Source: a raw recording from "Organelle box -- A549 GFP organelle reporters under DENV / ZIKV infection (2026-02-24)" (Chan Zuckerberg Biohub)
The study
Live human lung adenocarcinoma cells (A549), each well carrying one GFP-tagged organelle marker (six in all), were imaged in 3D every 6 h on a spinning-disk confocal, either infected with Dengue or Zika virus or left uninfected (two replicate wells).

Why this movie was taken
It is one of 9 fields from the Zika well (D2) with the TOMM70 marker, part of a systematic collection for comparing organelles across conditions; it was not chosen for any event. Left panel: GFP-TOMM70 (mitochondrial outer membrane), the archive's maximum projection, which may not span the whole cell depth; gamma 0.7, fixed contrast, brightest parts can saturate. Right panel: the same field in label-free phase reconstructed from brightfield, one plane. Four frames, at 0, 6, 12 and 18 h after the first; filming began a few hours after virus was added (exact delay and dose not given). Scale 0.352 µm per pixel. No channel shows which cells are infected; cells can move, divide or detach unseen between frames. Bleaching, drift and focus are uncorrected. Fields of one well may overlap and are not independent replicates.

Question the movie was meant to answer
Do the mitochondrial signal and the cells' appearance in phase change over 18 h in the Zika-exposed well, and if so how, compared with uninfected and Dengue wells?

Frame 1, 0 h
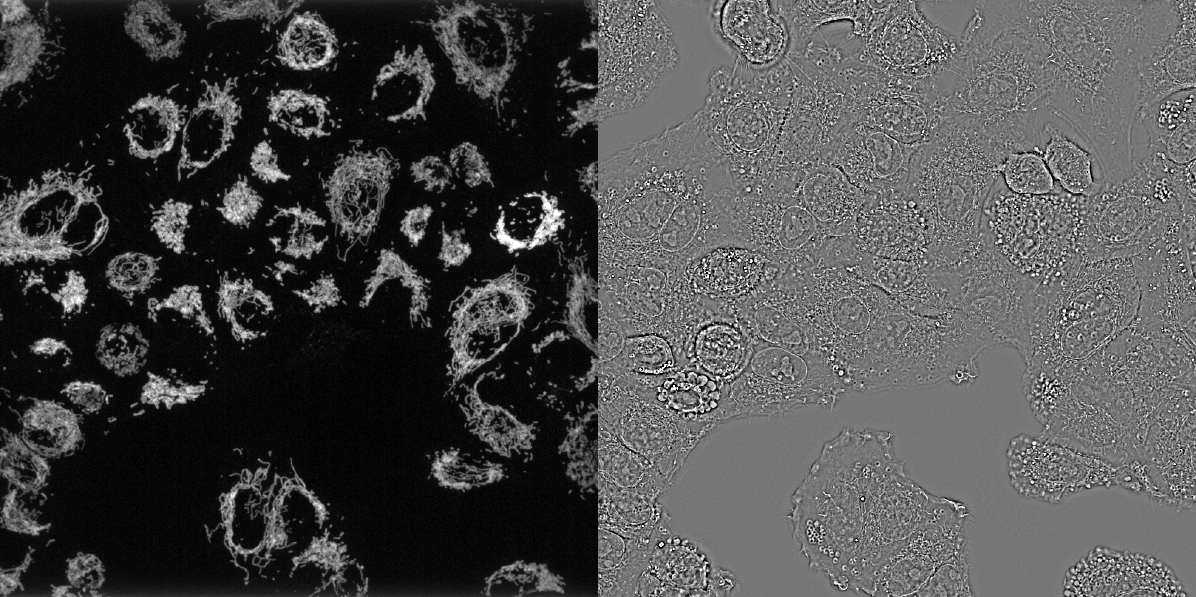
These A549 cells, an epithelial line from lung adenocarcinoma, carry GFP on TOMM70, an outer-membrane receptor that helps bring proteins, notably metabolite carriers, into mitochondria. The tag therefore outlines the mitochondria, which normally shift between tubes and fragments through fusion and fission and travel along microtubules. Zika virus replicates on remodelled ER, which contacts mitochondria. In other work, TOMM70 supports MAVS antiviral signalling, and flaviviruses have been reported to lengthen or fragment mitochondria depending on virus and cell type. The movie asks whether either the mitochondria or cell form changes over 18 h.

The population is already mixed. Some spread cells, including those at the left edge and in the lower island, keep long tubules wrapped around their nuclei. Many others gather short, crowded mitochondria into a compact mass beside the nucleus, leaving their periphery nearly empty. One cell's ring is far brighter, perhaps from higher tag expression or denser packing. In phase, most cells form a flat, adherent sheet with an open gap, while a few are rounded, tightly paired or full of granules and vesicles; division, stress or early infection could each explain these. Because virus was added hours earlier and infected cells are unmarked, this is a starting point, not an uninfected baseline.

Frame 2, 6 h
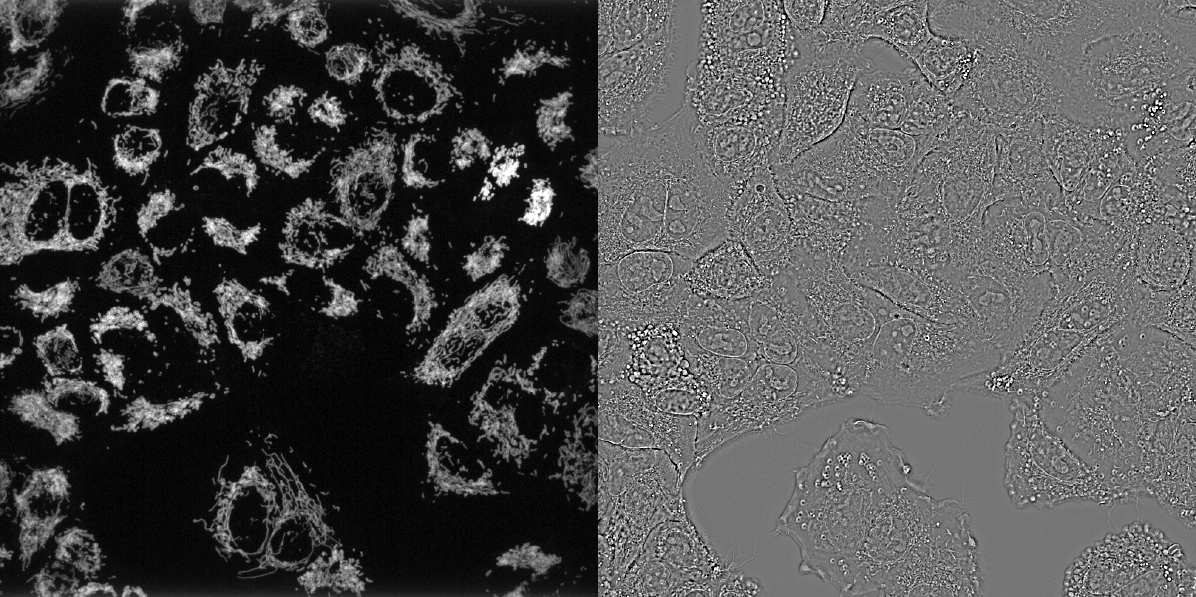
The culture is still dividing and spreading, with no sheet-wide mitochondrial collapse. The cell with the exceptionally bright TOMM70 ring has been replaced by two equally bright, compact clusters side by side, so it probably divided between frames and both daughters inherited its high tag level. Their short, clumped mitochondria could be left over from mitotic fission or reflect stress. The tightly paired, rounded cells nearby have given way to flatter ones, which favours recent division over death for that pair.

Mitochondrial form still differs from cell to cell. The left-edge cell and the lower island keep long tubules around their nuclei, and a cell beside the gap has become elongated, its tubules now running along its length, probably following reorganised microtubules. Many neighbours still hold crowded perinuclear crescents. In phase the vesicle-rich state proves changeable: the large granular cell below that pair and another in mid-sheet now give way to smooth, flat cells, so filling with vesicles does not commit a cell to die, unless these cells were replaced unseen. Other vesicle-rich cells remain, with a conspicuous cluster at the left. Nothing here yet separates a Zika effect from ordinary growth and migration.

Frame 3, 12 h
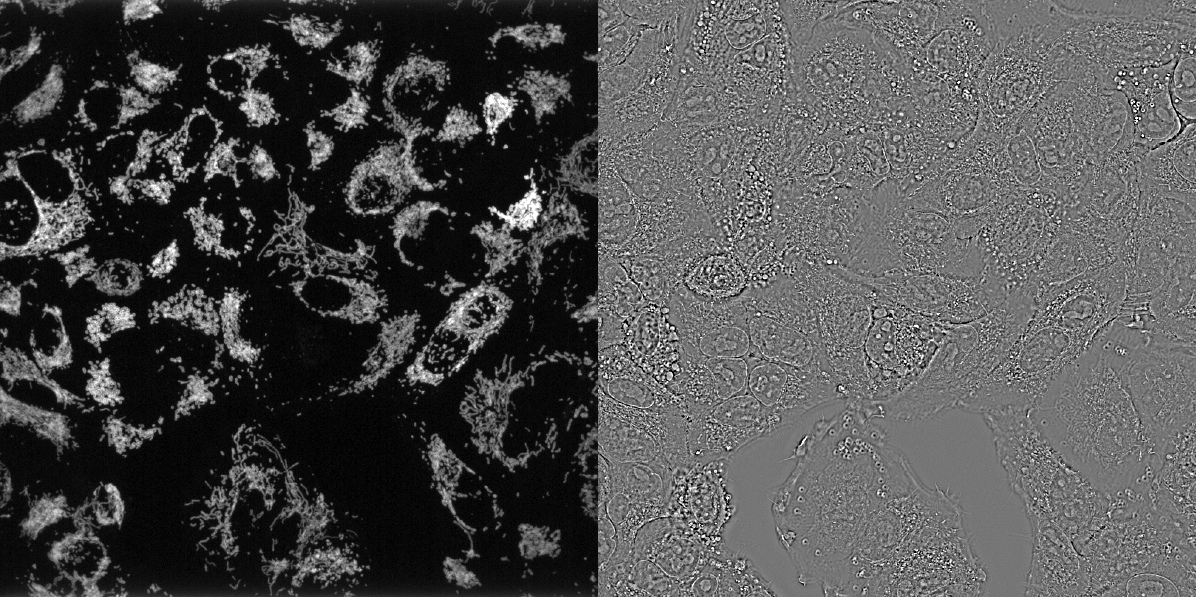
Mitochondrial networks are remodelling cell by cell, in both directions. The elongated cell beside the gap keeps its place and shape, but its long lengthwise tubules have become mostly short rods and dots around two nuclear spaces. A cell in the upper middle of the sheet, its nucleus also in place, has likewise lost a filamentous network to densely packed rods and dots. Fission has probably outpaced fusion in both, through infection, stress or preparation for division. Immediately beside it, a cell that held a ring of short tubules at 6 h has probably stretched them into long, branched ones: a nucleus still lies at almost the same spot, which makes remodelling in place likelier than arrival of another cell. Neighbours can therefore go opposite ways.

The two bright putative daughters have separated and one has sent out projections, consistent with surviving division products. Their still-dense mitochondria make leftover mitotic fission a weaker explanation, though saturation hides their form.

In phase, the lower island has spread to meet the sheet, splitting the gap. Nearby, a formerly flat cell has become compact and vesicle-filled; it barely expresses the tag, so its mitochondria cannot be judged. Other vesicle-rich cells also appear, possibly injured or infected, but most of the sheet stays attached.

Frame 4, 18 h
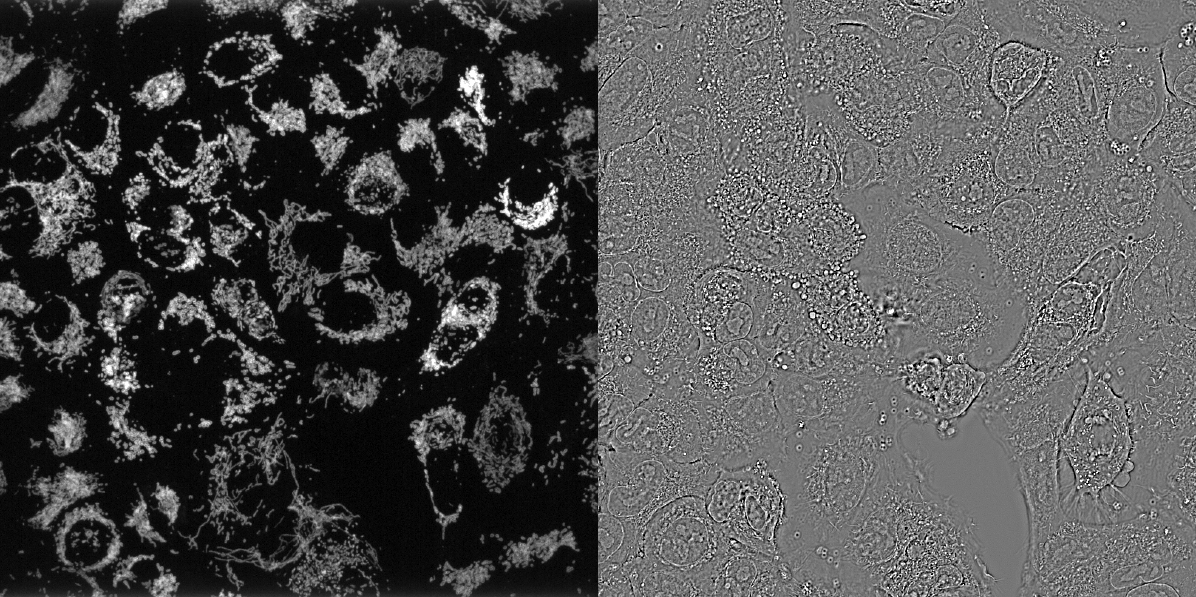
Part of the population is now contracting and filling with vesicles while other cells keep spreading and dividing. In the middle of the sheet a band of vesicle-rich cells has formed, with debris beside it. This suggests local injury, and late infection is a plausible cause. Yet the sheet has not torn there: the smooth area beside the band still carries fine texture, unlike the bare gap, so very thin lamellae of two flat cells probably cover it. One of these keeps long, branched tubules, and the lower island, also still tubular, has largely closed one gap. Where the sheet meets the remaining gap, a compact, granular pair now sits, this time with a visible TOMM70 network.

At the right, a flat cell has drawn in, leaving retraction fibres and surface blebs, and is probably in anaphase. Two dense plates about 13 µm apart flank a clear zone, as separating chromosome sets flank a spindle, and mitochondria, many still tubular, surround that zone. So cell division continues beside injury. The elongated cell remains fragmented around two nuclear spaces and clefts have opened at its border; after 6 h in this state, preparation for division looks less likely. In several left-central cells, mitochondria are short, separate rods and dots. One bright daughter now has a crescent around its nucleus, showing continued survival.

Over 18 h the responses diverge rather than converge on one mitochondrial form, and nothing in this field alone assigns them to Zika.

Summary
A549 cells continually balance mitochondrial fusion and fission while microtubule transport places the organelles; TOMM70 outlines their outer membrane. At 0 h, long perinuclear tubules in some spread cells coexisted with compact masses of short mitochondria in many others. By 6 h the brightest cell had probably divided, as two equally bright clusters replaced it, two vesicle-rich cells had given way to flat ones, and a cell beside the gap had elongated with lengthwise tubules. By 12 h that cell and another in the upper middle had gone over to rods and dots, while the latter's neighbour had probably lengthened its tubules in place. The lower island was spreading to meet the sheet. By 18 h, short mitochondria were conspicuous in left-central cells; the left-edge cell had gathered its network to one side but kept connected tubules. Vesicle-rich cells formed a band beside debris, next to thin lamellae rather than bare substrate. A cell at the right was probably in anaphase, and one bright cell, probably a daughter, survived. Division, spreading and probable injury thus ran side by side.

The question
Partly. Both mitochondria and phase appearance changed, but unevenly. The elongated cell lost its tubules between 6 and 12 h and had not recovered them at 18 h, while the island and mid-sheet cell kept theirs. Short, separate pieces rose from about 18 to 22% of traced mitochondrial length here and from 19 to 27% in another field of the same well. Three uninfected fields went from 15–20% to 17–21% and one Dengue field from 18 to about 20%, so this field alone barely exceeds the controls. Crowded masses are poorly resolved by such tracing. TOMM70 brightness within mitochondria stayed nearly level (about 3% higher at 18 h, saturation aside); total signal rose about 24%, mostly because mitochondria covered more of the field.

Phase separates the wells better. The strongly textured share of the field, which includes vesicle-rich and rounded cells, rose between 12 and 18 h from about 8 to 16% here and from 6 to 18% in the second Zika field, against 5–8% in the uninfected and Dengue fields over that interval. Vesicle-rich cells also occur without virus, so the look is not specific. In other work Zika causes ER-derived vacuoles and paraptosis-like death (PMC6971992) and mitochondrial fragmentation in neural cells (PMC7785723). The late rise fits a Zika effect, but with one Zika well, few fields and infected cells unmarked, it is not established.

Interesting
1. Long tubules persist mainly in broad, flat cells, especially the island, and broad cells in uninfected wells have them too. Spreading or local crowding, rather than infection, may shape the network. Moderately sure of the pattern, unsure of the cause. Test: measure tubule length against cell area and density in uninfected wells, then stain for viral envelope or NS3.

2. The left-edge cell, the island and the elongated cell each show two nuclear spaces in more than one frame. They may be binucleate from failed cytokinesis, or closely apposed daughters; moderately sure of the pairing only. Test: membrane and DNA labels with imaging every few minutes.

3. The compact, vesicle-filled cell beside the gap at 12 h has little TOMM70 signal. It may be a low expresser, so tag-based scoring could miss injured cells. At 18 h a compact pair close by does carry the tag, so it may include a different cell that contracted. The vesicles might be swollen ER, lysosomes or lipid droplets. Fairly sure of the low signal at 12 h, unsure of identity later. Test: untagged TOMM20 antibody, ER, lysosome and lipid stains, viral antigen and a death dye.

